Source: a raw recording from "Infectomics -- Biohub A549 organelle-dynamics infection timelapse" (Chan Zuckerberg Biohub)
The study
Live A549 human lung adenocarcinoma cells carrying a fluorescent organelle reporter and a viral-infection sensor are filmed over time on Mantis, a combined label-free and light-sheet microscope, with or without flavivirus infection. With this marker there are six uninfected fields (well C1) and six Zika virus fields, MOI 5 (well C2).

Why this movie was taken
It is one of the uninfected control fields (no virus or vehicle added), for comparison with the infected ones. Nobody chose it for what it shows; it may be uneventful. Top: fluorescence projection, green = G3BP1 (cytosolic; gathers in stress granules), magenta = mCherry infection sensor. From general knowledge, not the record, such sensors are anchored in the endoplasmic reticulum and enter the nucleus once cut by viral protease. Bottom: label-free phase, same field, one plane. 66 frames, 30 min apart, 3.5 to 36 h after the other wells were infected; 0.186 µm per pixel. Frame 46 is empty (black). The projection may miss part of the cells' depth; gamma is 0.7, contrast is fixed and the brightest parts can saturate. Bleaching, drift and focus are uncorrected. Fields of one well may overlap.

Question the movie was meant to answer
Without virus, how do G3BP1 and sensor distribution, cell shape and cell number behave over this period, and does anything change?

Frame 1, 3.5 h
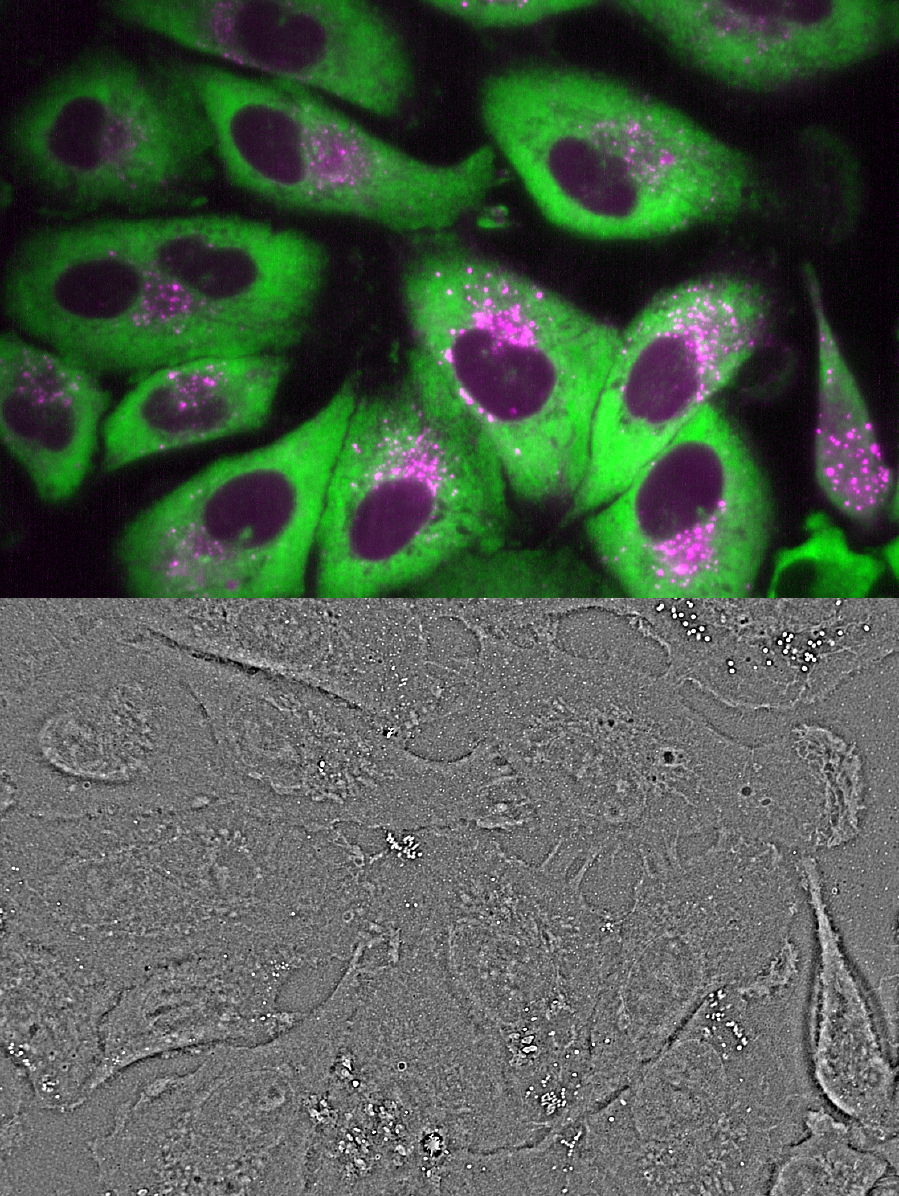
These A549 cells are unstressed and uninfected, spread as a loose epithelial sheet with gaps still to fill. G3BP1, an RNA-binding protein, is even through the cytoplasm and excluded from the nuclei, with no stress granules visible. In other work, it condenses with untranslated mRNA when translation initiation stalls, as stress or a virus can cause, so its smooth spread suggests that translation is not broadly blocked.

The infection sensor should stay tethered to the ER until viral protease frees its mCherry to enter the nucleus. Its bright signal sits in puncta clustered beside the nucleus, where mCherry, which resists degradation, has probably built up in lysosomes, though Golgi or aggregates are possible. Beneath the puncta, the better-expressing cells also show a dim network and a thin rim around the nucleus, as expected for sensor in the ER and the nuclear envelope continuous with it. Nuclei carry a faint, even signal. A G3BP1-bright cell at the lower-right corner shows no mCherry at all, so this nuclear baseline belongs to the sensor rather than to background. Sensor load and G3BP1 level differ between neighbours, so expression is uneven before any challenge.

One cell at the left holds two nuclei, possibly from an earlier failed cytokinesis. Phase shows thin lamellae and fine fibres bridging gaps, signs of adhesion and probably migration, and a narrow, tapered cell at the right with little G3BP1 and scattered puncta. Without protease, the control tests whether sensor stays out of nuclei and G3BP1 stays dispersed as cells move, divide or die.

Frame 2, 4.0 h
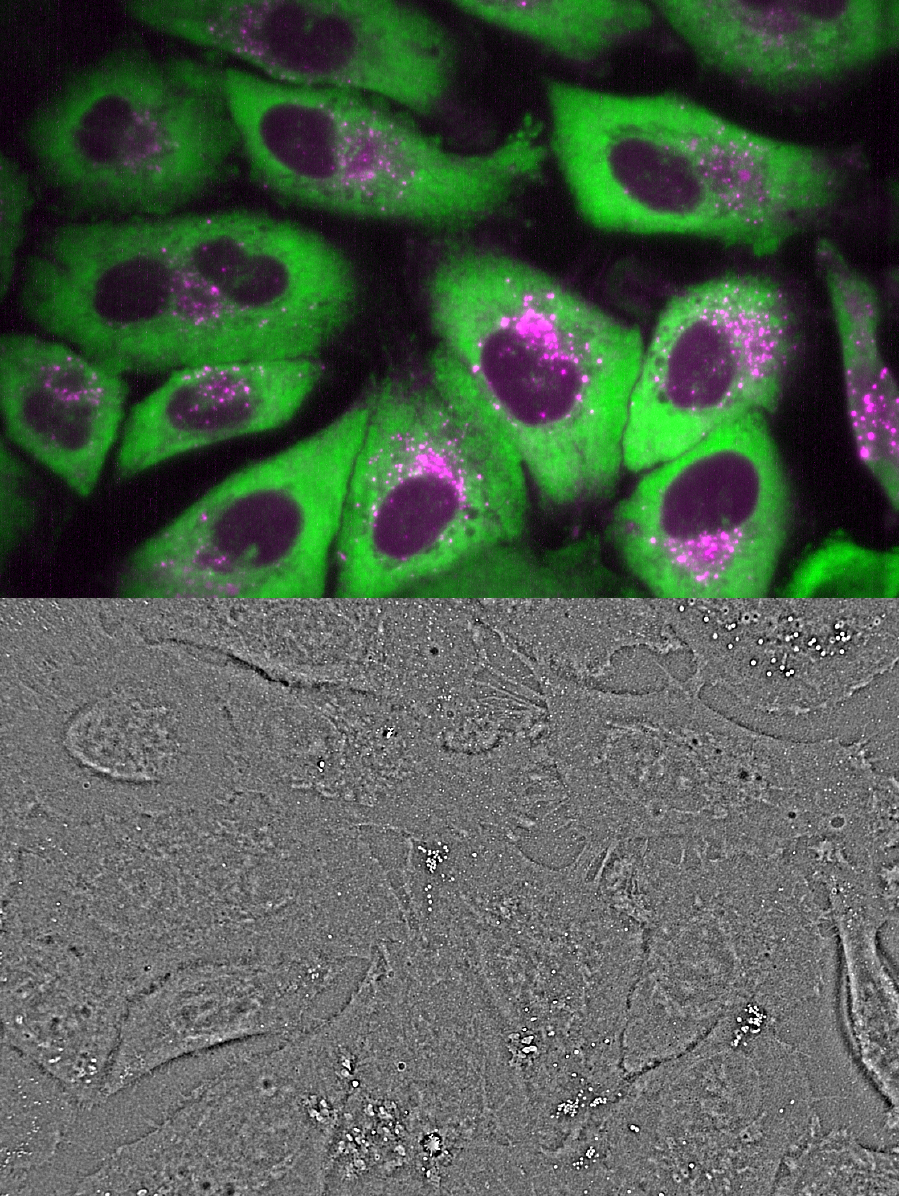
The cells remain unstressed and motile. Beyond the rightward field drift all cells share, the upper-right cell's nucleus and trailing edge have both moved further right, so the whole cell is migrating. It travels toward the ruffled lamella seen ahead of it earlier, as expected if actin protrusion leads and the rear detaches. Phase shows fine fibres fanning across the gap behind it, perhaps retraction fibres, though its neighbour's frayed process also reaches into this gap. At the right, the tapered cell's tip has broadened, which suggests partial spreading.

G3BP1 stays diffuse, without granules. Small dark holes beside the nucleus in the middle-right cell are probably vesicles or vacuoles excluding cytosol.

Sensor puncta have rearranged within half an hour, most clearly in the central cell, consistent with mobile organelles. Those overlying nuclei probably sit above or below them in projection; diffuse nuclear mCherry has not clearly risen, so nothing suggests cleavage.

The binucleate cell's second nucleus now looks lobed, or is two overlapping nuclei, so my earlier count may be low.

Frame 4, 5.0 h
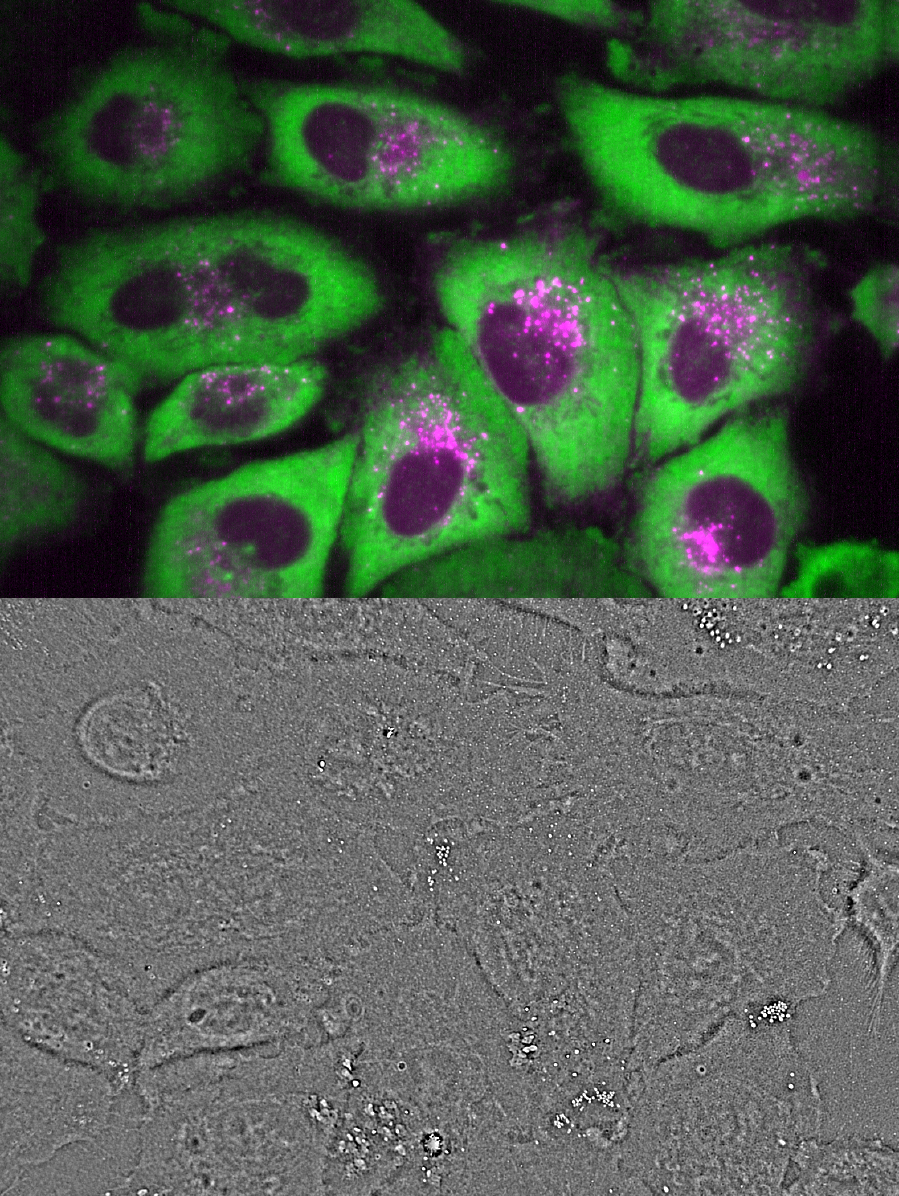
The sheet is rearranging by migration and reshaping, still without signs of stress. The upper-middle cell withdrew its frayed process by 4.5 h and became a compact oval while its nucleus advanced about 6 µm. Actomyosin contraction probably pulled the process in, though a lamella too thin for G3BP1 to reveal could remain. The upper-right cell keeps travelling rightward. The field as a whole shifted by less than 2 µm over this hour, so drift alone does not explain these movements.

The middle-right cell widened into the gap as the tapered cell became triangular, shrank back and largely left the field, leaving a tip with spiky, probably retraction, fibres. The widening cell's G3BP1 dimmed and stayed smooth: flattening puts less cytosol in the light path, so protein loss need not be invoked.

Sensor puncta spread out in that cell, while those in its lower neighbour gathered against and over the nucleus. Diffuse nuclear mCherry stays low, and no stress granules or divisions appear.

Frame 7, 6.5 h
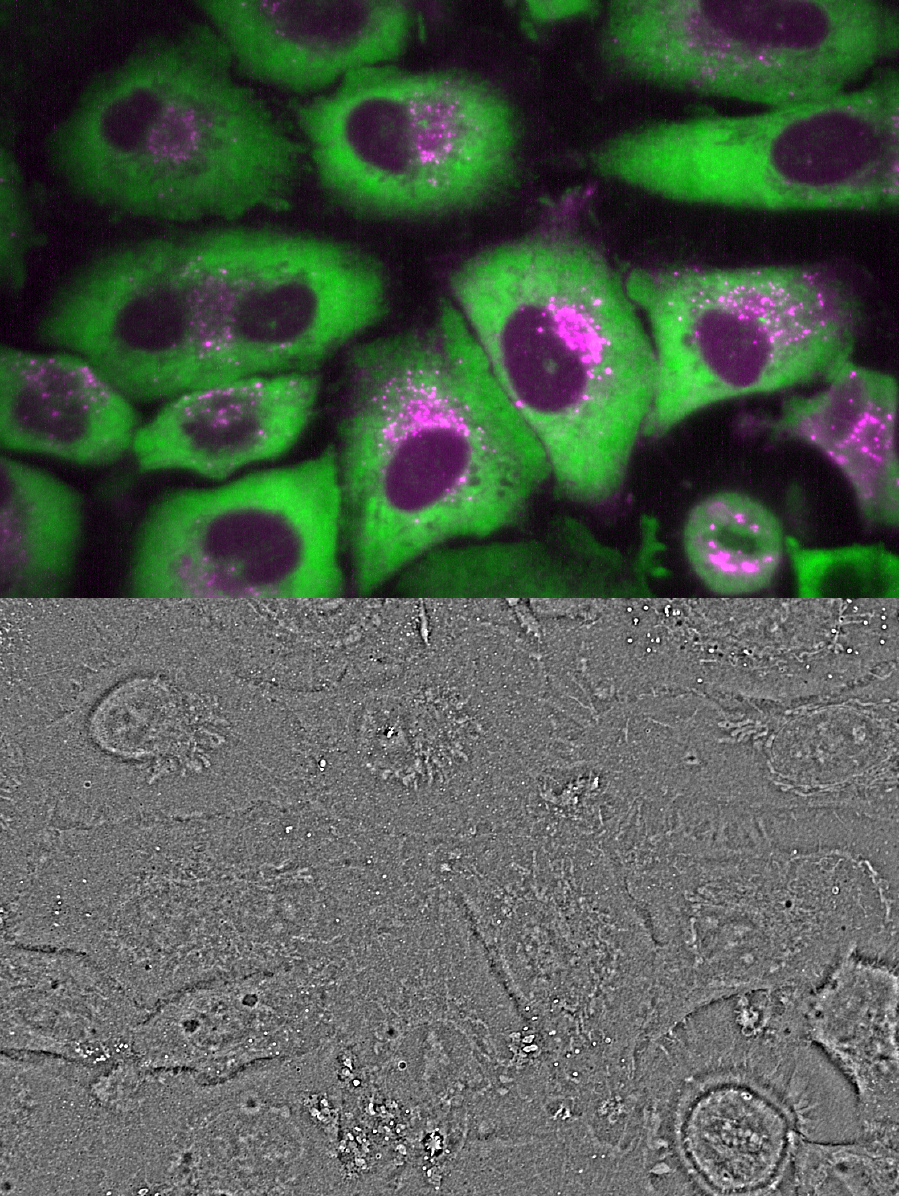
The lower-right cell has entered mitosis, the first seen here. Between 6.0 and 6.5 h it retracted its spread body into a sphere about 19 µm across, still tethered by radiating retraction fibres. Its round nucleus is gone: G3BP1 now surrounds a small, dark elongated zone, probably chromosomes gathered in a plate after nuclear envelope breakdown, so it is near metaphase. Sensor puncta, which were encircling the nucleus by 6.0 h, form a ring around that zone. G3BP1 stays smooth, which argues against a stress response.

A cell with low G3BP1 and bright puncta, probably the earlier tapered one, has re-entered and now touches the middle-right cell. The upper-right cell has advanced roughly 18 µm beyond drift, drawing out a tapered rear. Puncta in the central cell packed against its nucleus, perhaps through dynein transport.

The binucleate cell shows two smooth nuclei, so the original count stands. Interphase nuclei show no clear mCherry rise.

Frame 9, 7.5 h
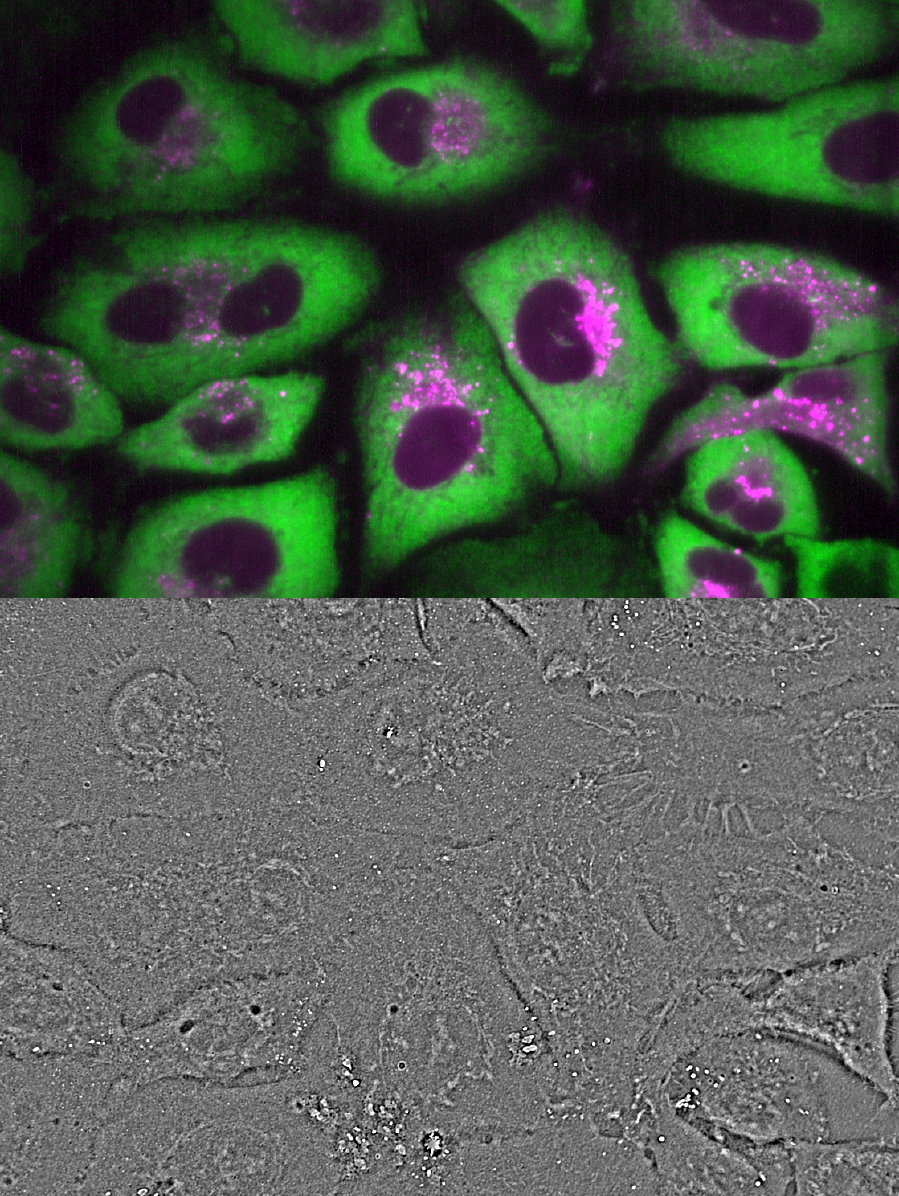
The mitotic cell has divided into two daughters that are flattening into early G1. They lay apart by 7.0 h, within half an hour of the metaphase-like stage, separated at right angles to the presumed plate as anaphase predicts, which supports that reading. Both nuclei already excluded G3BP1, so their envelopes had re-formed and nuclear transport had probably resumed. Each daughter inherited sensor puncta, now clustered beside its nucleus. The upper daughter's nucleus looks two-lobed at 7.5 h, perhaps normal early-G1 irregularity, though missegregated chromosomes could do this.

The low-G3BP1 cell has extended a long process between the upper daughter and the middle-right cell, into space the parent vacated on rounding. The upper-right cell's rear advanced another 10 µm or so, leaving probable retraction fibres.

The central cell's nucleus has become kidney-shaped around its puncta cluster, with a faint internal G3BP1 streak, probably an envelope fold. G3BP1 forms no granules, and nuclear mCherry stays low even after division.

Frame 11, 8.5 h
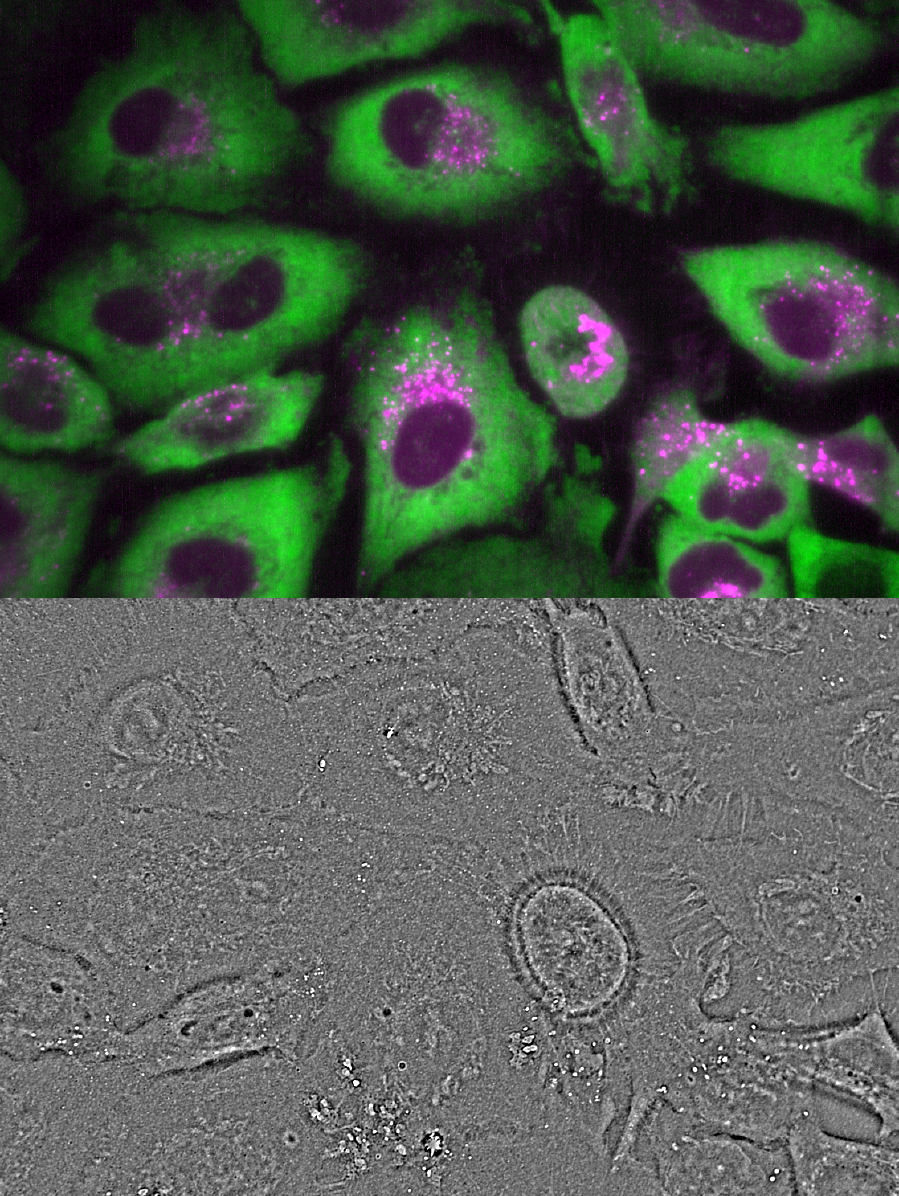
The central cell has now entered mitosis, the second to do so in about two hours. At 8.0 h it was still spread, with an intact kidney-shaped nucleus; by 8.5 h it was an oval of roughly 18 by 25 µm ringed by retraction fibres. G3BP1 fills the former nuclear space except for a small dark patch, probably condensing chromosomes, so the envelope has broken down and it is probably in prometaphase. The smooth, unblebbed outline argues against death. The puncta hold together as a crescent beside the chromosomes; their earlier packing and the nuclear dent may have been preparation for mitosis, when dynein can indent the nucleus near centrosomes.

Neighbours push into the freed space: the dim lower cell extends a ragged lamella, and the low-G3BP1 cell's process broadens and carries puncta. A slender cell migrates in from above, ragged front leading.

The upper daughter's nucleus remains lobed as it spreads, making a brief early-G1 irregularity less likely. G3BP1 stays granule-free.

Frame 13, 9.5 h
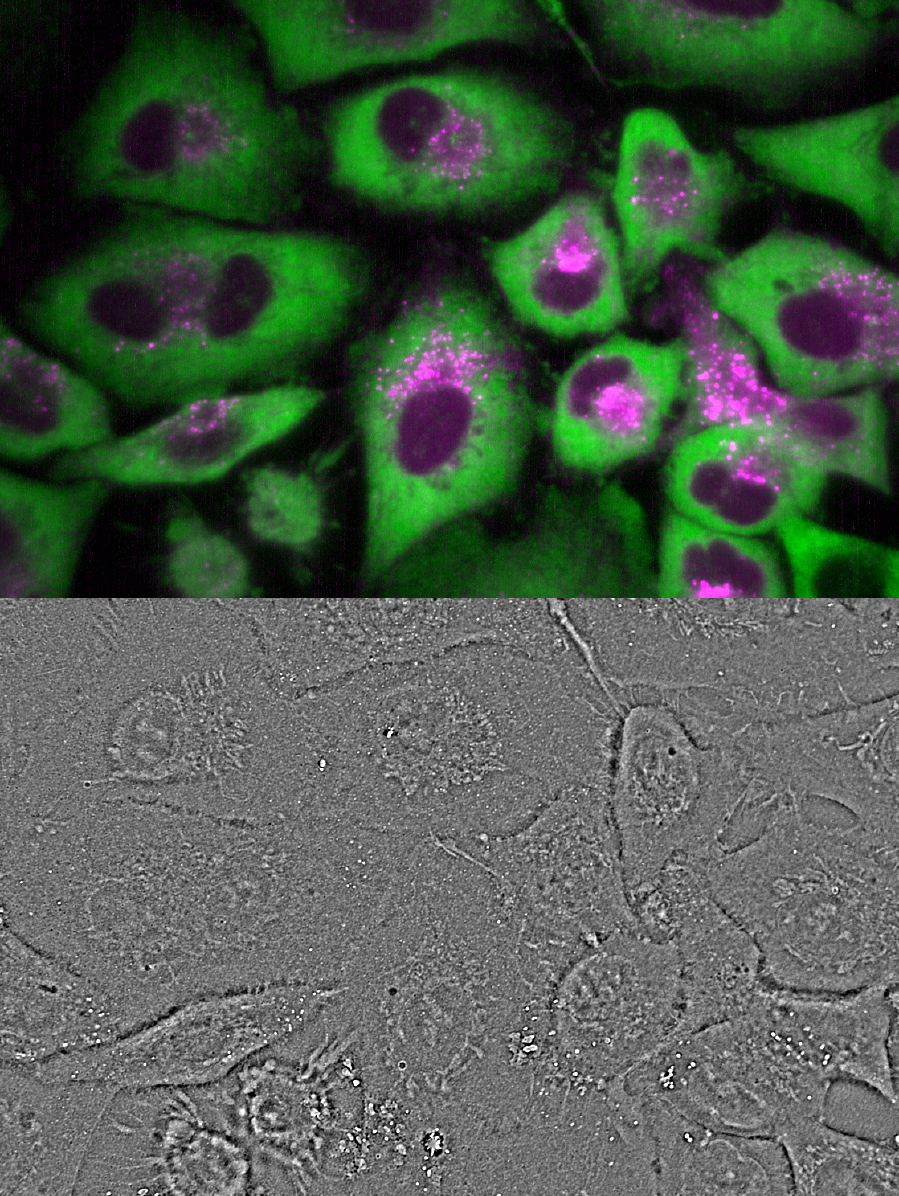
The central cell has completed division, and a third mitosis, in the lower-left cell, has probably reached cytokinesis or just passed it. The central cell had two rough-edged daughters by 9.0 h, confirming the earlier mitotic reading. By 9.5 h they are flattening, with G3BP1 excluded from re-formed nuclei. Puncta seemed unequally shared at 9.0 h, but now both daughters carry a juxtanuclear cluster, so some were probably outside the projected depth. Depth and flattening could likewise explain the daughters' G3BP1 brightening without new synthesis.

The lower-left cell drew in its edge by 9.0 h as its nuclear outline faded. It is now two small, dim bodies with ragged edges and retraction fibres, resembling the central daughters at 9.0 h. Death remains possible until nuclei reappear.

The slender cell pulled its rear inward, leaving a thin tether, while the low-G3BP1 cell shifted its process upward between neighbours. The earlier upper daughter's nucleus remains lobed, favouring a lasting abnormality. Interphase cells show no stress granules or clear rise in nuclear mCherry.

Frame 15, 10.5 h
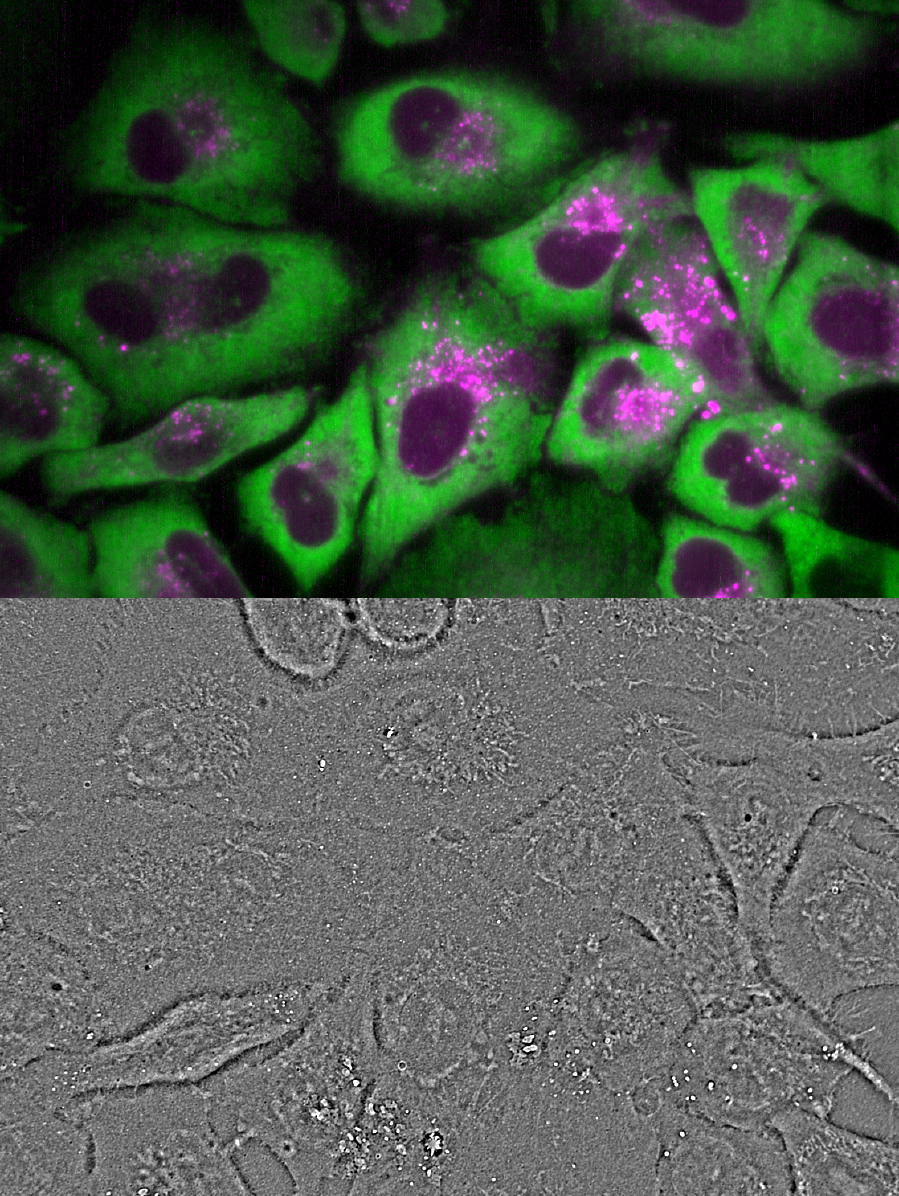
The third division is now confirmed, and a fourth has followed quickly. The two dim lower-left bodies had dark, G3BP1-excluding nuclei by 10.0 h and are flattening by 10.5 h with juxtanuclear puncta, so they are live daughters in early G1 and death is ruled out. Their G3BP1 brightened greatly within half an hour, probably because the rounded cells sat partly outside the projected depth. The cell at the top edge was spread at 9.5 h, drew in to a thick, sharp-edged body by 10.0 h, and is now two touching rounded cells, probably at late cytokinesis.

The low-G3BP1 cell has migrated up and left: its nucleus moved more than 20 µm and its rear thinned into a tail carrying puncta. The slender cell lost its tether, compacted, then re-elongated beside it.

The central daughters' nuclei are enlarging, as resumed import predicts, while the earlier upper daughter's stays lobed. G3BP1 remains granule-free, and nuclear mCherry shows no clear rise.

